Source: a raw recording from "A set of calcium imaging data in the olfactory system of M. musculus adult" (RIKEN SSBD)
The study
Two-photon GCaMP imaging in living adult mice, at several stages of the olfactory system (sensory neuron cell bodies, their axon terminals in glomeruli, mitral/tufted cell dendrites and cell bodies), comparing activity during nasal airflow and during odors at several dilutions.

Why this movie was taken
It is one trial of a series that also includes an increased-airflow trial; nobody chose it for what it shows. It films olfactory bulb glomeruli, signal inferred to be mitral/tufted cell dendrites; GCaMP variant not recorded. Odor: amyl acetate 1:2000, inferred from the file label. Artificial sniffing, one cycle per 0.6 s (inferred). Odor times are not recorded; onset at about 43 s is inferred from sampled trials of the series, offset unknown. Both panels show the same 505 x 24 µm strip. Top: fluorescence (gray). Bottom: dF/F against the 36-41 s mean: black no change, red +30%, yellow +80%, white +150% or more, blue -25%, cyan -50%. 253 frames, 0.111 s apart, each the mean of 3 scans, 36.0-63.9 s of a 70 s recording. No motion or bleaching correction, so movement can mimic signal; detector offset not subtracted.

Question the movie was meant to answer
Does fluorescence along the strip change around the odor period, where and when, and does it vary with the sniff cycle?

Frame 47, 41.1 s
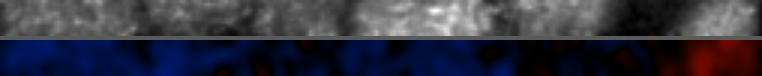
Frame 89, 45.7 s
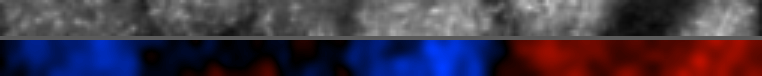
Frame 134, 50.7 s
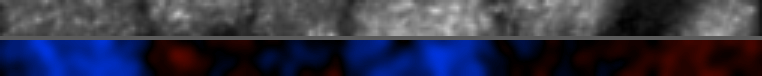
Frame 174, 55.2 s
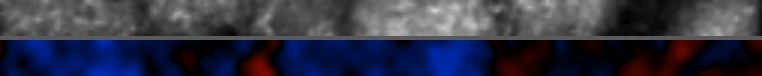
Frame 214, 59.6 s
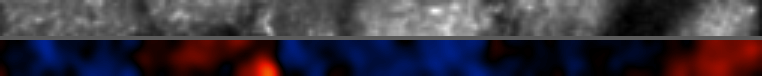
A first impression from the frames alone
Suppression is uneven inside a single glomerulus, in a stable spatial pattern. Seen: from 44.7 to 55.9 s the deepest drop repeatedly lies in the part of the brightest glomerulus nearer the fifth, while the other half is less reduced and a small spot at one edge stays near baseline. The pattern is similar in almost every sampled frame. Established: tufts of several mitral and tufted cells and of local interneurons share one glomerulus. Inference: different cells or subcompartments may be suppressed by different amounts, or inhibition may be stronger on the side facing the excited neighbour. An unsubtracted offset and uneven out-of-focus light could also scale dF/F locally.

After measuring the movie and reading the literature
Odor quiets one half of a glomerulus more
In one recording of one mouse, a smell dimmed one half of a single olfactory glomerulus about 1.7 times more than the other half; part of that is optical dilution, a smaller part is not, and its cause is untested.

What cannot be tested comes first: there is no second odor trial, no single-cell labelling and no depth series, so the cause of what follows is open. The evidence is one glomerulus in one odor trial plus one airflow trial of the same strip.

The first reader saw that odor darkens the brightest glomerulus unevenly. That is correct. The half toward glomerulus 5 falls by 0.156, the other by 0.093, with the same sign in 18 of 18 sniff cycles. The pixel pattern repeats between the two halves of the odor period (r = 0.91), although quiet post-odor frames also give 0.59. Movement was under 0.25 µm.

Much of this is ordinary. The deeper half is brighter and more sniff-modulated, and these two properties account for 79% of the map, as dilution by inert light would give. Dividing suppression by sniff amplitude cancels such light and leaves a ratio of 1.42 (1.29-1.51), or 1.31 for whole halves, and above 1 at 8 of 8 split positions. It shrinks to 1.23 with the post-odor reference, and glomerulus 1 gives 1.08. All 18 odor cycles lie outside the 22 no-odor cycles of that movie, but only 7 lie outside the slow drift seen in the airflow movie. The excess is therefore likely, not certain.

Two further differences favour unlike signals in the two halves. The deeper half lags by 13-19 ms in both movies before stimulation, while glomerulus 1's halves do not differ. It also rises less with airflow (0.76), though glomerulus 1 shows a similar trend (0.83), so this is weaker support. At equal signal in the shallow half, the deep half is at -0.141 in odor, near -0.08 before and after, and intermediate, -0.114, after airflow.

Unequal mixing of processes in one glomerulus is the best-supported cause, at about 40%. Mitral cells lock later than tufted cells and sister cells can differ in sign, but identity here is inference. Out-of-focus light from an unseen glomerulus could mimic every difference. Inhibition from the facing neighbour is weak: the gap persists after glomerulus 5 is back at baseline, and published imaging links suppression mostly to reduced glutamate input.

The likely source paper could not be read. The nearest opened paper reports microdomains of sensory axons in about 5% of control glomeruli. What is left as new is a single postsynaptic-looking case, useful mainly as a caution against averaging over a glomerulus.

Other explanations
(a) Static background, offset or brightness scaling as the whole story, with the remainder being slow drift between halves: accounts for most of the map (R² 0.79), and no-stimulus drift in the airflow movie overlaps 11 of 18 odor cycles. Against: a switch on and off with odor, 18 of 18 cycles below all 22 no-odor cycles of the same movie, and the phase lag in both movies. ~15%.
(b) Out-of-focus or neuropil signal from another structure mixed into L (earlier in phase, excited by air, less suppressed by odor): reproduces all three differences. Glomerulus 3 is a poor source (its odor rise ends ~45.5 s and it hardly responds to air), but an unseen glomerulus above or below is not tested. ~22%.
(c) Saturation plus slower kinetics in R: saturation alone fails the matched-L test; slow linear kinetics alone predicts larger air/sniff, not 0.76. Together possible. ~12%.
(d) Inhibition from the side facing excited glomerulus 5: for it, R-L is deepest (-0.078) just after that glomerulus peaks, r = -0.61; against, the gap stays -0.05 to -0.07 when glomerulus 5 is at 0-1%, and the deepest columns (142-150) are not the facing edge. ~5%.
(e) Two abutting glomeruli or mixed receptor input: against, high correlation; but microdomains occur in ~5% of control glomeruli. ~6%.
(f) Movement <1%.

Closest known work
Nearest: PMC6265328 (opened, passages): two-photon pixel maps show functional microdomains inside single mouse glomeruli, 24.7% without OMP, ~4.8% in controls. Same: contiguous subregions of one glomerulus respond differently. Differs: sensory axon terminals, mixed receptor input. Left as new: only that one glomerulus with inferred mitral/tufted signal shows uneven suppression with a sniff-phase difference.
PMC5890244 (opened, passages): sister mitral/tufted cells are excited, inhibited or unresponsive to the same odor. Differs: spikes, no map within the glomerulus.
PMC6597857 (opened, passages): sister superficial tufted cells differ in timing; detecting suppression depends on baseline activity. Differs: cell bodies.
PMC7378796 (opened, passages): mitral and tufted cells differ in sniff phase without odor. Differs: somata, electrophysiology.
PMC8059884 (opened, passages): glomerular calcium suppression nearly always matches reduced glutamate signal. Differs: whole glomeruli.
PMC8270923 (opened, passages): at least two axon groups per glomerulus in Xenopus larvae. Differs: presynaptic, amphibian.
PMC11908152 (opened, passages): suppression in mitral/tufted glomeruli, per glomerulus.

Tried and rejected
Rejected: motion (<0.25 µm); clipping (air ratio repeated from the dF/F panel, same 0.76); one shared signal with a fixed transfer curve; facing-neighbour inhibition as main cause.
Only partly rejected: background scaling (sup/sniff; 99 of 99 brightness- and sniff-matched pixel pairs deeper in R, but blur makes pairs non-independent).
Measurements against my reading: R² 0.79 for brightness and sniff; post-odor map r 0.59; sup/sniff falls to 1.23 with post-odor reference, G1 1.08 (CI just above 1) and G1 air/sniff 0.83; only 7 of 18 odor cycles exceed all no-stimulus drift; post-airflow dip 1.12, CI includes 1.
Processing: the dF/F panel has a 4 µm blur and 8-bit colour, and frames average 3 scans (111 ms). Blur can spread the border and edges but not create a difference between cores 10 µm apart; the averaging is equal for both halves, so a 13-19 ms lag is obtainable only by fitting many cycles; scan order within a ~3 ms line is too small (inference). Baseline choice matters, as above. A 24 µm strip may sample an unrepresentative slice.
Cannot be run: second odor trial, sparse labelling, depth series.

